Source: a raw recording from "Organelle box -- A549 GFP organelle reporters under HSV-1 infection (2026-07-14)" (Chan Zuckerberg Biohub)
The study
Live A549 human lung adenocarcinoma cells, each well carrying one GFP-tagged organelle marker, are left uninfected or given mCherry-tagged herpes simplex virus 1 (HSV-1) at MOI 3 and imaged on a spinning-disk confocal.

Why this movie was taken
It is one of 32 infected fields (wells C6, D6) with this marker, alongside 17 uninfected control fields (A6, B6); it was not chosen for what it shows. This field is from well D6, with virus added. Four panels of the same field: top left, GFP-tagged ATP1B3 (plasma membrane marker), a maximum projection that may not span the cells' whole depth; top right, label-free phase, one plane; bottom left, the virus's mCherry, which fills infected cells, one plane; bottom right, Hoechst (DNA), one plane. Six frames at 0, 3, 6, 9, 12 and 15 h after virus was added; 0.351 µm per pixel. Cells can move, divide or detach unseen between frames. Fluorescence is shown at fixed contrast with gamma 0.7, and the brightest parts can saturate. Bleaching, drift and focus are not corrected. Fields of one well may overlap and are not independent replicates.

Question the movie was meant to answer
Over 15 h after virus is added, do the GFP marker, cell shape, mCherry signal and nuclei change, and if so when and in which cells?

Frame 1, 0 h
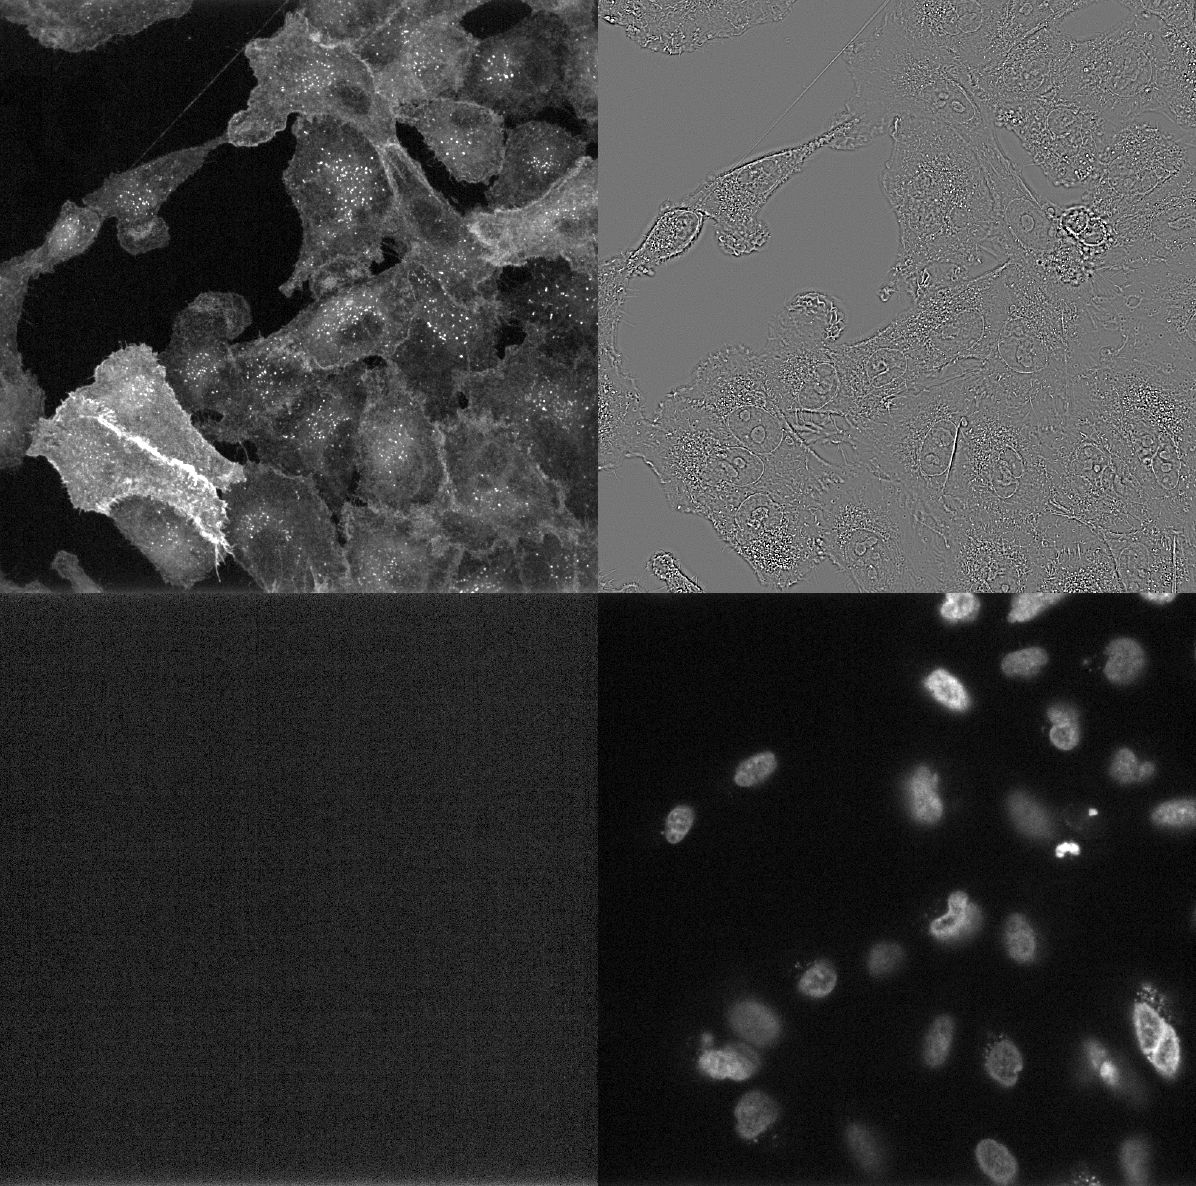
These A549 lung epithelial cells maintain their Na⁺ and K⁺ gradients with the Na⁺/K⁺-ATPase. Its β subunits, including the GFP-tagged ATP1B3 here, help the catalytic α subunit fold, leave the ER and reach the plasma membrane. Accordingly, ATP1B3 outlines cell edges, fine protrusions and contacts, while bright puncta inside most cells are probably endosomal, lysosomal or secretory pools. Expression varies: two nuclei flank an intense ridge in the brightest patch, suggesting two high-expressing neighbours, perhaps sisters, whose membranes overlap at their contact.

HSV-1 is known to fuse with host membranes, deliver its genome to the nucleus, express genes in a cascade and replicate DNA in nuclear compartments that displace host chromatin. The experiment asks whether this takeover alters the surface marker, adhesion and nuclei, and in which cells. At MOI 3, most cells should receive virus if all are equally susceptible.

At 0 h, no cell shows mCherry above background, as expected before viral expression; this cannot reveal whether particles have bound. Most cells are flat and spread in a sheet with gaps, and their nuclei are mostly oval, some lobed. One rounded cell already has compact, fragmented-looking DNA, so it is probably dying independently of viral replication and sets a baseline for death.

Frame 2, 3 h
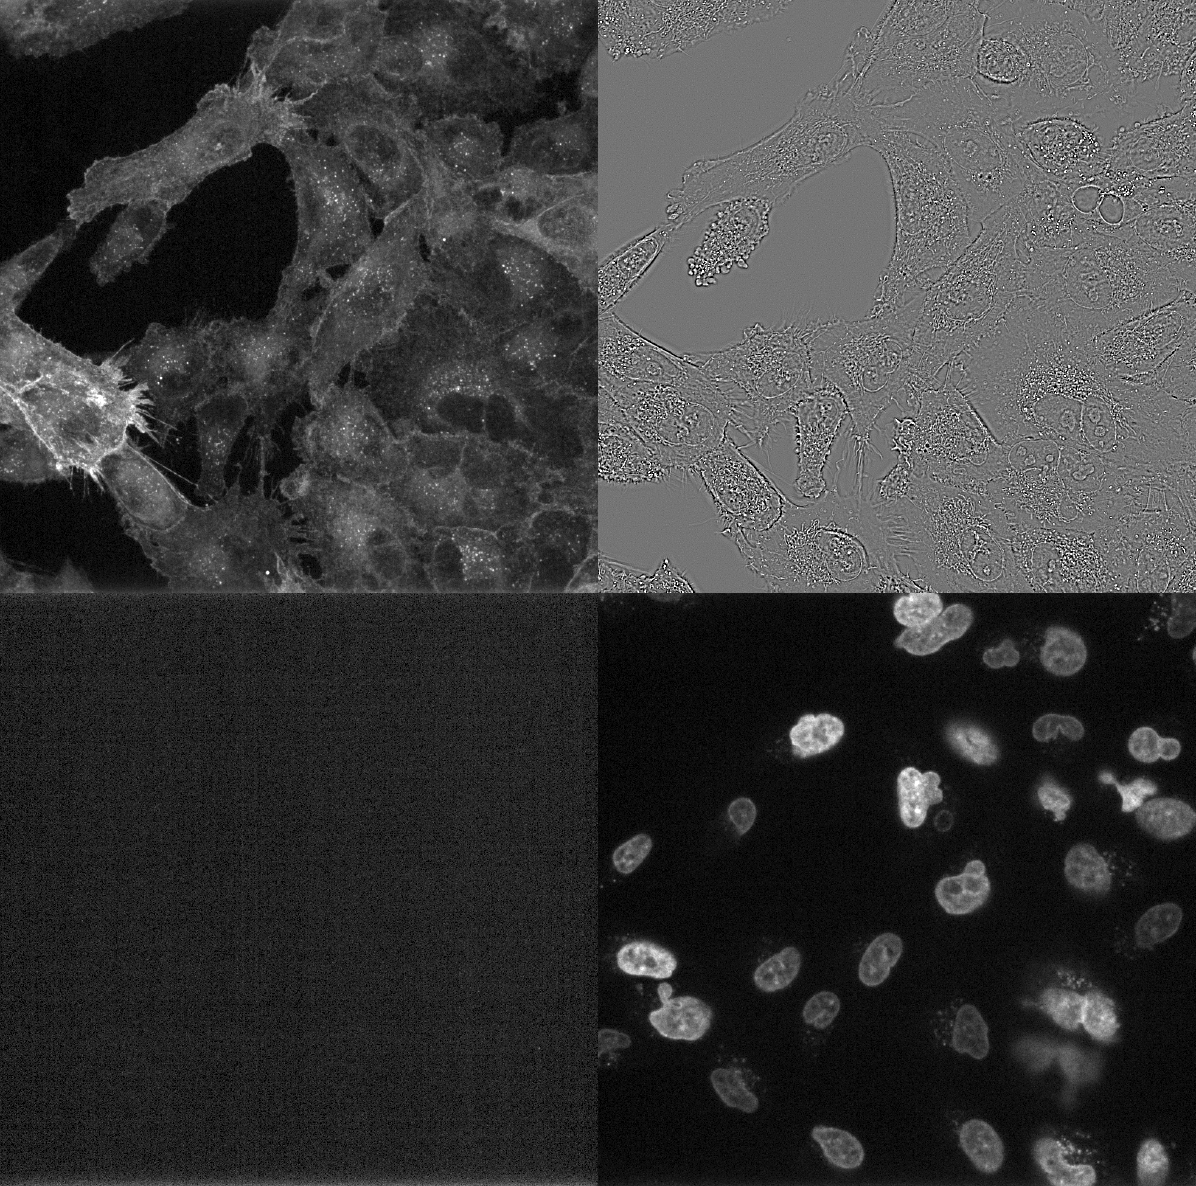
The cells are still in the phase before detectable viral reporter expression: no cell shows mCherry above background at 3 h. HSV-1 entry and immediate-early transcription are typically under way by now, but mCherry must still accumulate and mature, so this silence does not show which cells are uninfected.

The surface pump marker, however, is already falling. ATP1B3 signal over the cells drops by about a quarter in three hours, against about 5% in three uninfected control fields, so bleaching alone does not explain it. Host shutoff plus normal turnover, or faster degradation, could; the frames do not tell which.

Meanwhile the epithelial sheet rearranges. Cells bordering the gap elongate, and several carry spiky ATP1B3-lined edges and thin strands, probably retraction fibres. The high-expressing patch shifts and loses its long ridge, consistent with overlapping membranes separating. Several cells become more compact and thicker in phase. Control cells stay flat and spread into their gaps over the same interval, so this may be an early response to virus, although ordinary motility contributes.

Nuclei show no consistent remodelling; lobed ones were present at 0 h, and sharper chromatin probably reflects focus. The dying cell's condensed DNA is gone, leaving two round, ATP1B3-poor vesicles between misshapen nuclei, probably the pair already visible in that cell at 0 h.

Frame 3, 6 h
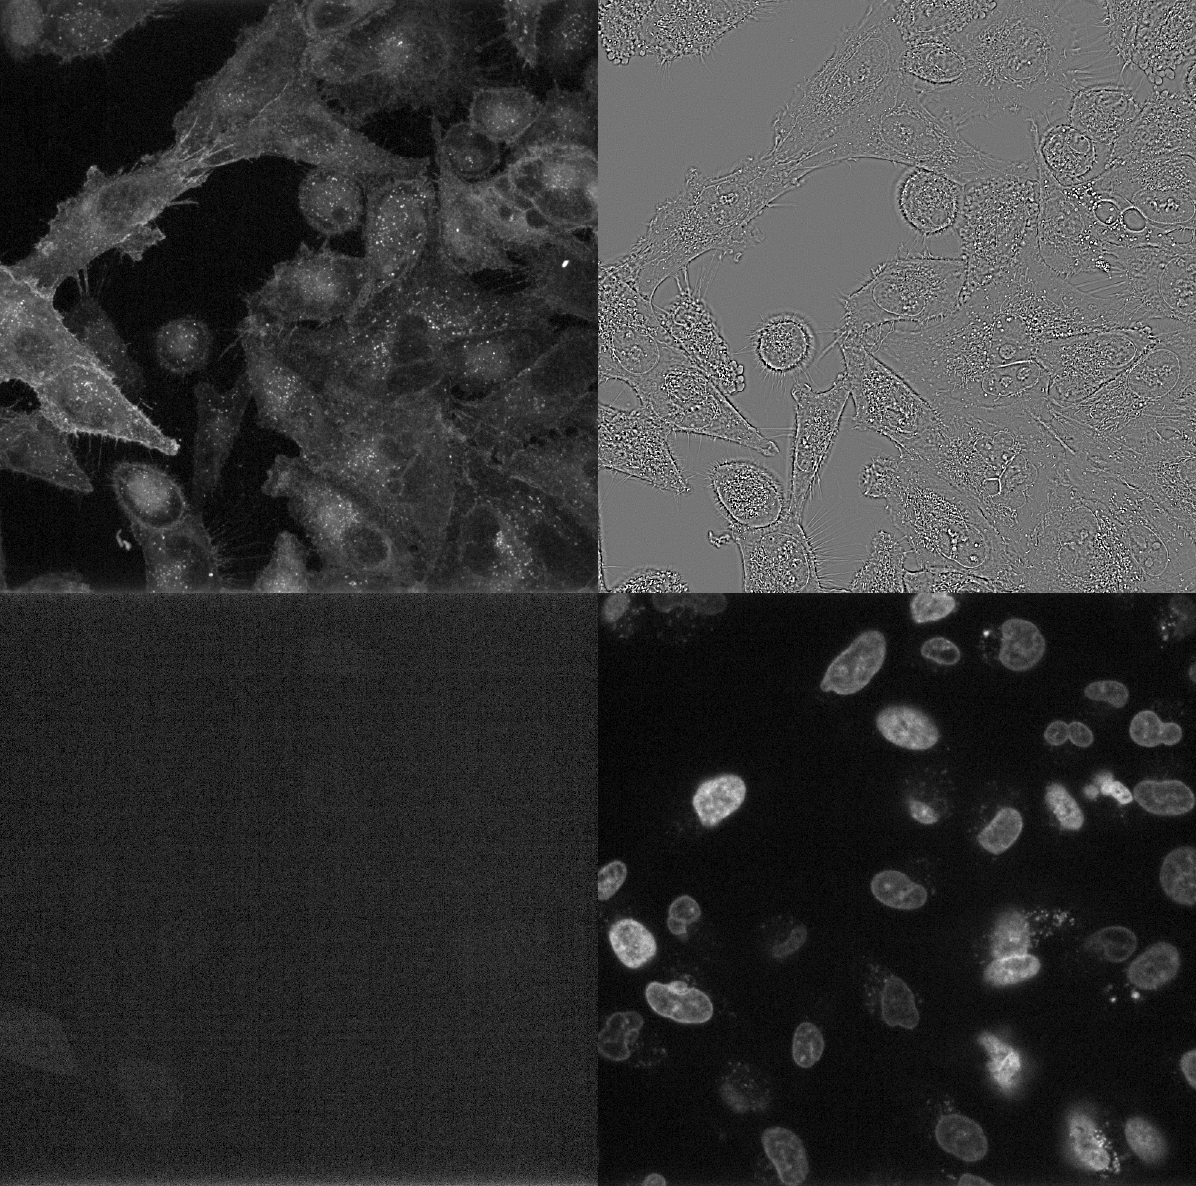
At least three cells have now begun making detectable viral reporter: faint mCherry fills a spread, tapered cell at the left edge of the sheet, the compact, rounding cell near it, and a compact cell at the far end of the cell bridge across the gap. A fourth, large spread cell is probably just crossing background. mCherry must be made and mature before it shows, so viral gene expression in these cells probably began earlier. The dark cells may be lagging or uninfected; onset is known to vary by more than 3 h between cells in one HSV-1 infection (PMC5671993).

Their nuclei are changing too. The tapered and the compact bridge cell have a DNA rim around a dimmer interior, and the spread cell shows a weaker version. This fits viral replication compartments beginning to push chromatin outward; in Vero cells large compartments form from about 4 h (PMC6832731). A few nuclei in dark cells look similar, so folding, focus or infection before detectable reporter could contribute.

Several cells have meanwhile rounded up, including one in the gap ringed by fine retraction fibres, although the cells still cover about the same area. Two of the rounded cells carry reporter and the others do not clearly, so rounding alone does not identify infection here. They show no condensed chromosomes, which argues against mitosis; some dim nuclei probably lie outside the single Hoechst plane because the cells are taller.

ATP1B3 still marks edges, fibres and puncta, but its signal over the cells is now little more than half its 0 h level, while control fields keep about 85 to 95%.

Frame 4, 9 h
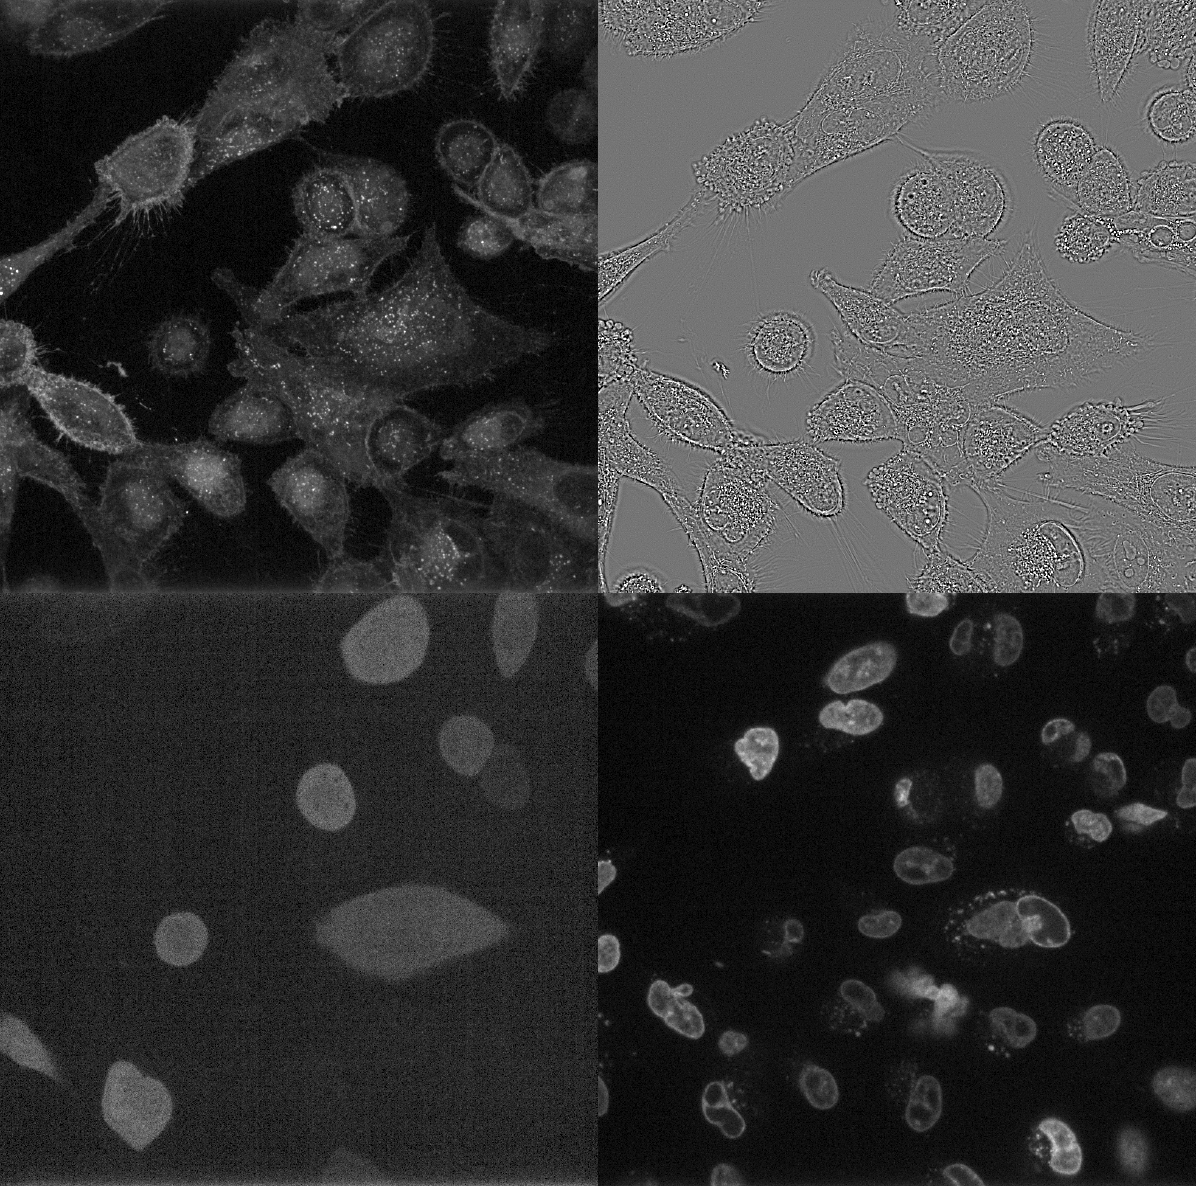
Viral gene expression has now spread and strengthened: about a dozen cells contain clear or faint mCherry, against three or four at 6 h. Onset remains staggered, and dark cells may be late or uninfected. The round cell in the gap and another that rounded by 6 h are now positive, so in these cells rounding preceded clear reporter. It is not a reliable sign alone, since some compact cells remain dark and the large positive cell is still spread.

Several mCherry-positive cells now show nuclei with a thin DNA rim around a cleared interior, including one of two nuclear profiles in that spread cell. This continues the clearing begun at 6 h and fits viral replication compartments pushing host chromatin outward, although focus and nuclear folding could contribute.

The sheet has broken into clusters joined by strands as cells retract, and cell cover falls for the first time, whereas uninfected control sheets close their gaps by now. Weakened adhesion with continued contractility is the probable cause: in infected fibroblasts, HSV-1 lowers integrin-adhesion gene expression and many of these proteins by 8 h (PMC7925104).

ATP1B3 still marks edges, fibres and puncta in positive cells, but its signal over the cells is less than half the 0 h level. Cells without reporter have dimmed as well, and control fields have lost only about 6 to 16%, so this is a general loss of the marker in the infected well, not bleaching alone.

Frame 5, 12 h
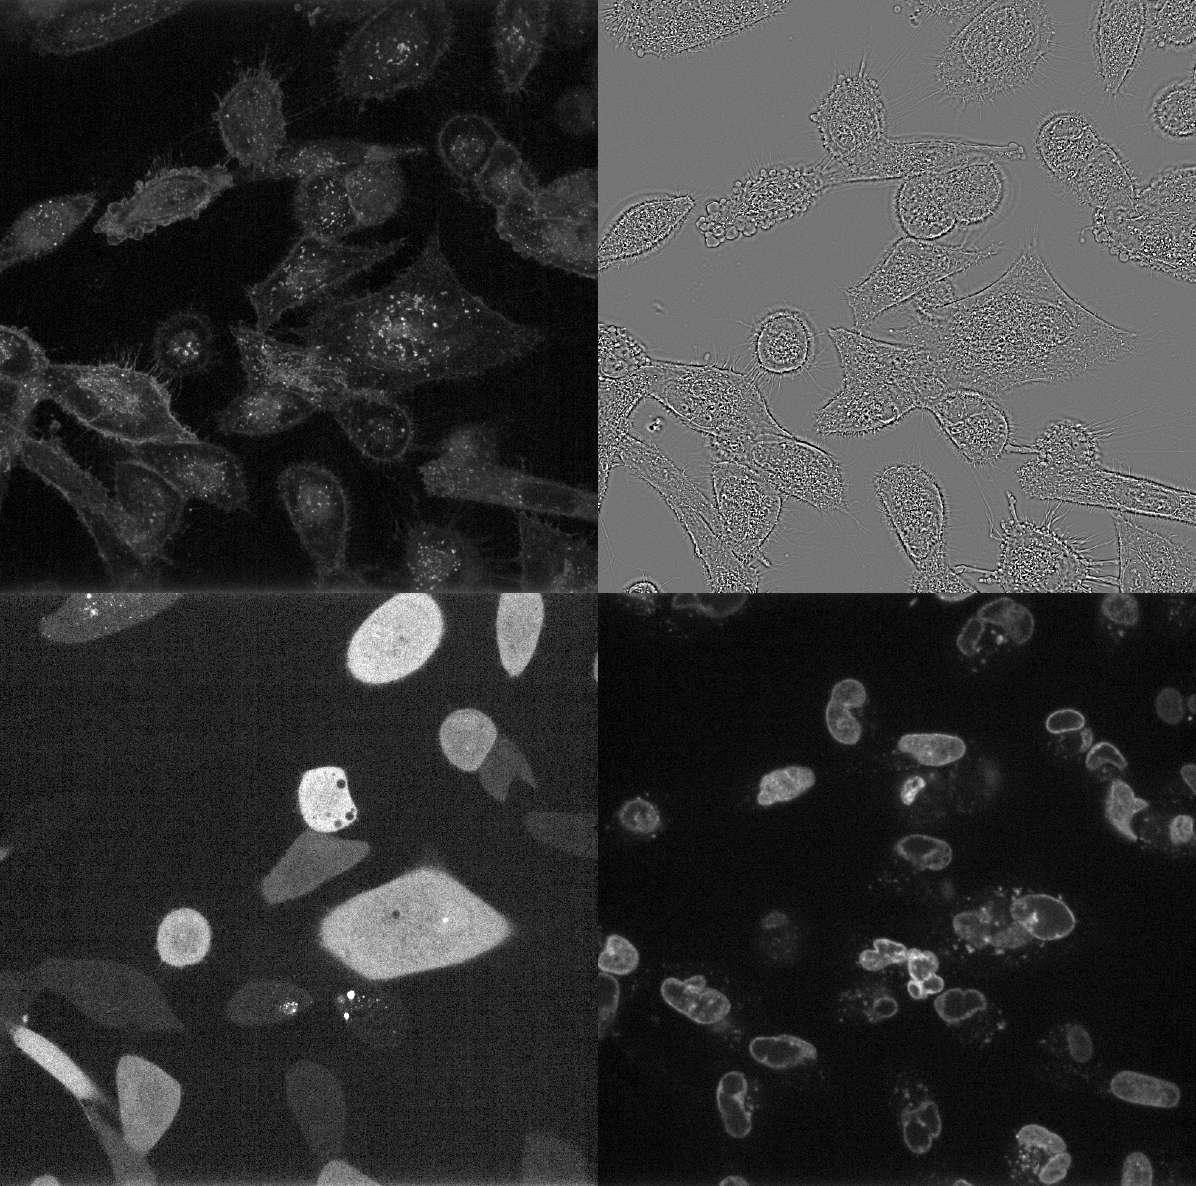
Viral gene expression is now strong in the early cells and still recruiting late ones: about twenty cells contain mCherry, against about a dozen at 9 h, and cells already positive are far brighter. The faint newcomers, including several spread cells, show that at least some dark cells were lagging. Three dim cells also hold bright mCherry grains, perhaps in lysosomes, since mCherry resists degradation, or from engulfed debris. One bright rounded cell, pressed against a dark round neighbour since 9 h, has clear vacuoles that exclude mCherry and a concave face toward that neighbour.

More nuclei now show a DNA rim around a cleared, often lobed interior: most measurable nuclei in positive cells do, but few in dark cells and almost none in uninfected control fields. This strengthens the case for viral replication compartments, though some of these cells are barely positive.

In several strongly positive cells, including the spread cell and the round cell in the gap, ATP1B3 puncta look coarser and gather near the nucleus, possibly through altered Golgi or endosomal traffic. Edges persist but are dim, and signal over the cells is about a third of its 0 h level while control fields keep 80% or more. Bleaching therefore explains only a minor part. Dark cells dim too, so the loss does not simply follow reporter level. A heavily blebbing cell remains mCherry-dark, so blebbing alone does not identify infection.

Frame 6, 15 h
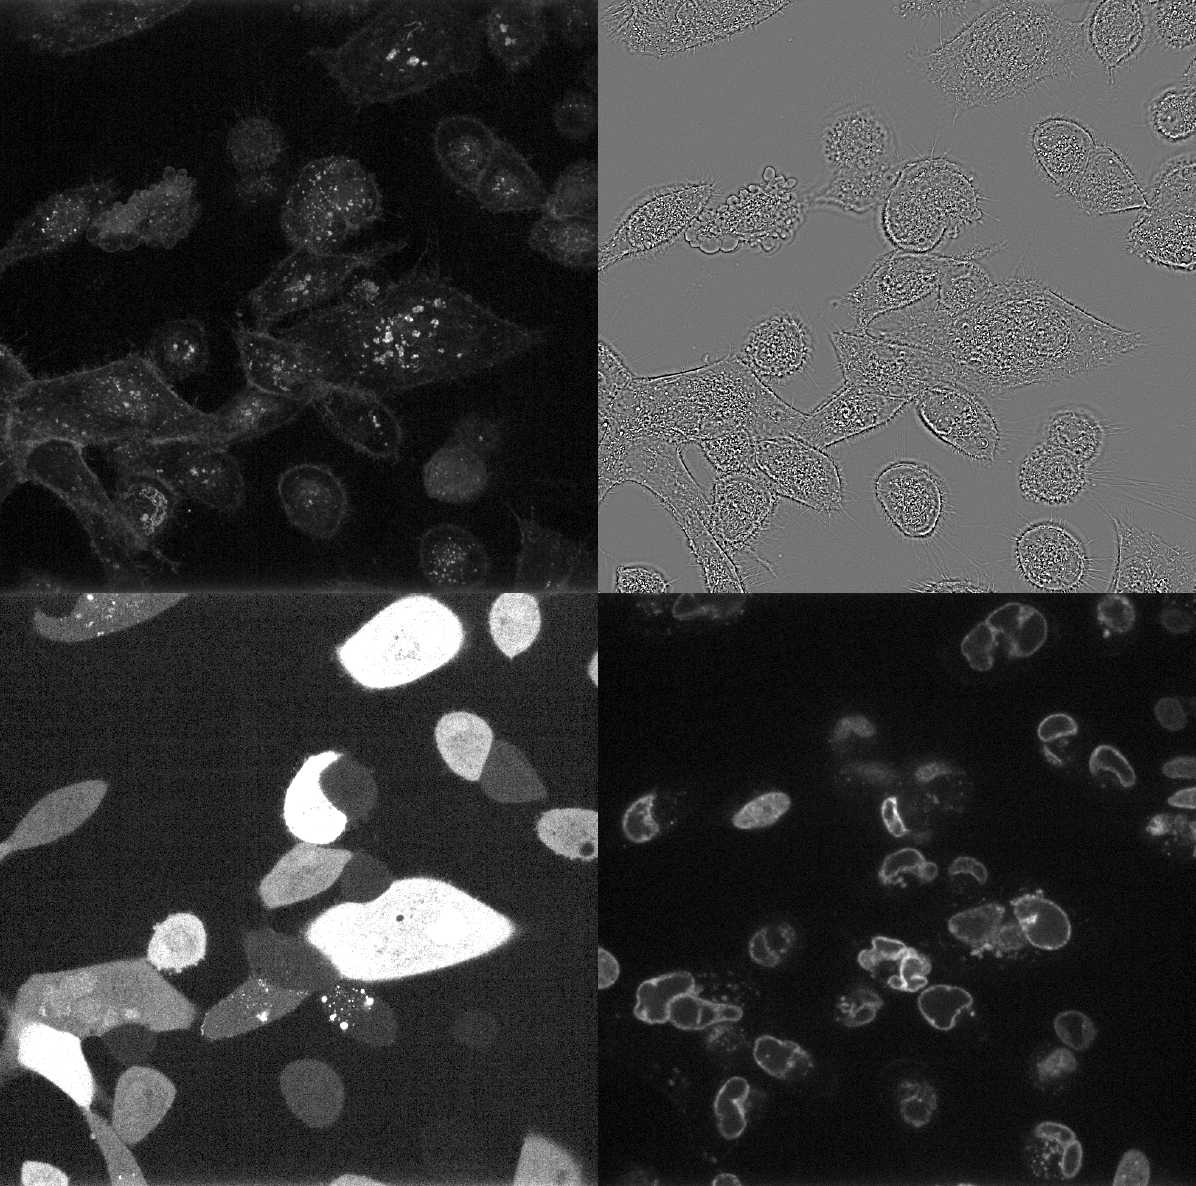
Viral gene expression now reaches most of the field, with about twenty-five mCherry-positive cells against about twenty at 12 h. Early expressers saturate, while newcomers, including a tapered cell beside the blebbing one, still lag. mCherry is brighter over nuclei in the spread cell and a broad cell at left with several nuclear profiles, suggesting nuclear accumulation. Sharp boundaries between bright and dim neighbours argue against cytoplasmic mixing by fusion there.

The vacuolated cell has brightened and become a crescent around the round neighbour it was already touching, which is now faintly positive. Its vacuoles are no longer visible, so they did not herald rapid lysis. More nuclei show thin DNA rims, consistent with expanding replication compartments.

In the spread cell and other strong expressers, ATP1B3 puncta are larger, some ring-like, while edges are faint. In the spread cell they have become fewer as the largest grow to nearly 3 µm across, as if smaller carriers had merged or clustered into swollen endosomes or altered Golgi. Signal over the cells is down to about a quarter of its 0 h level, while control fields keep at least three quarters, so the infected cells have lost much of the tagged pump as well as redistributing the rest. More cells round up, but the blebbing cell remains mCherry-dark, with a compact nucleus lacking a cleared interior.

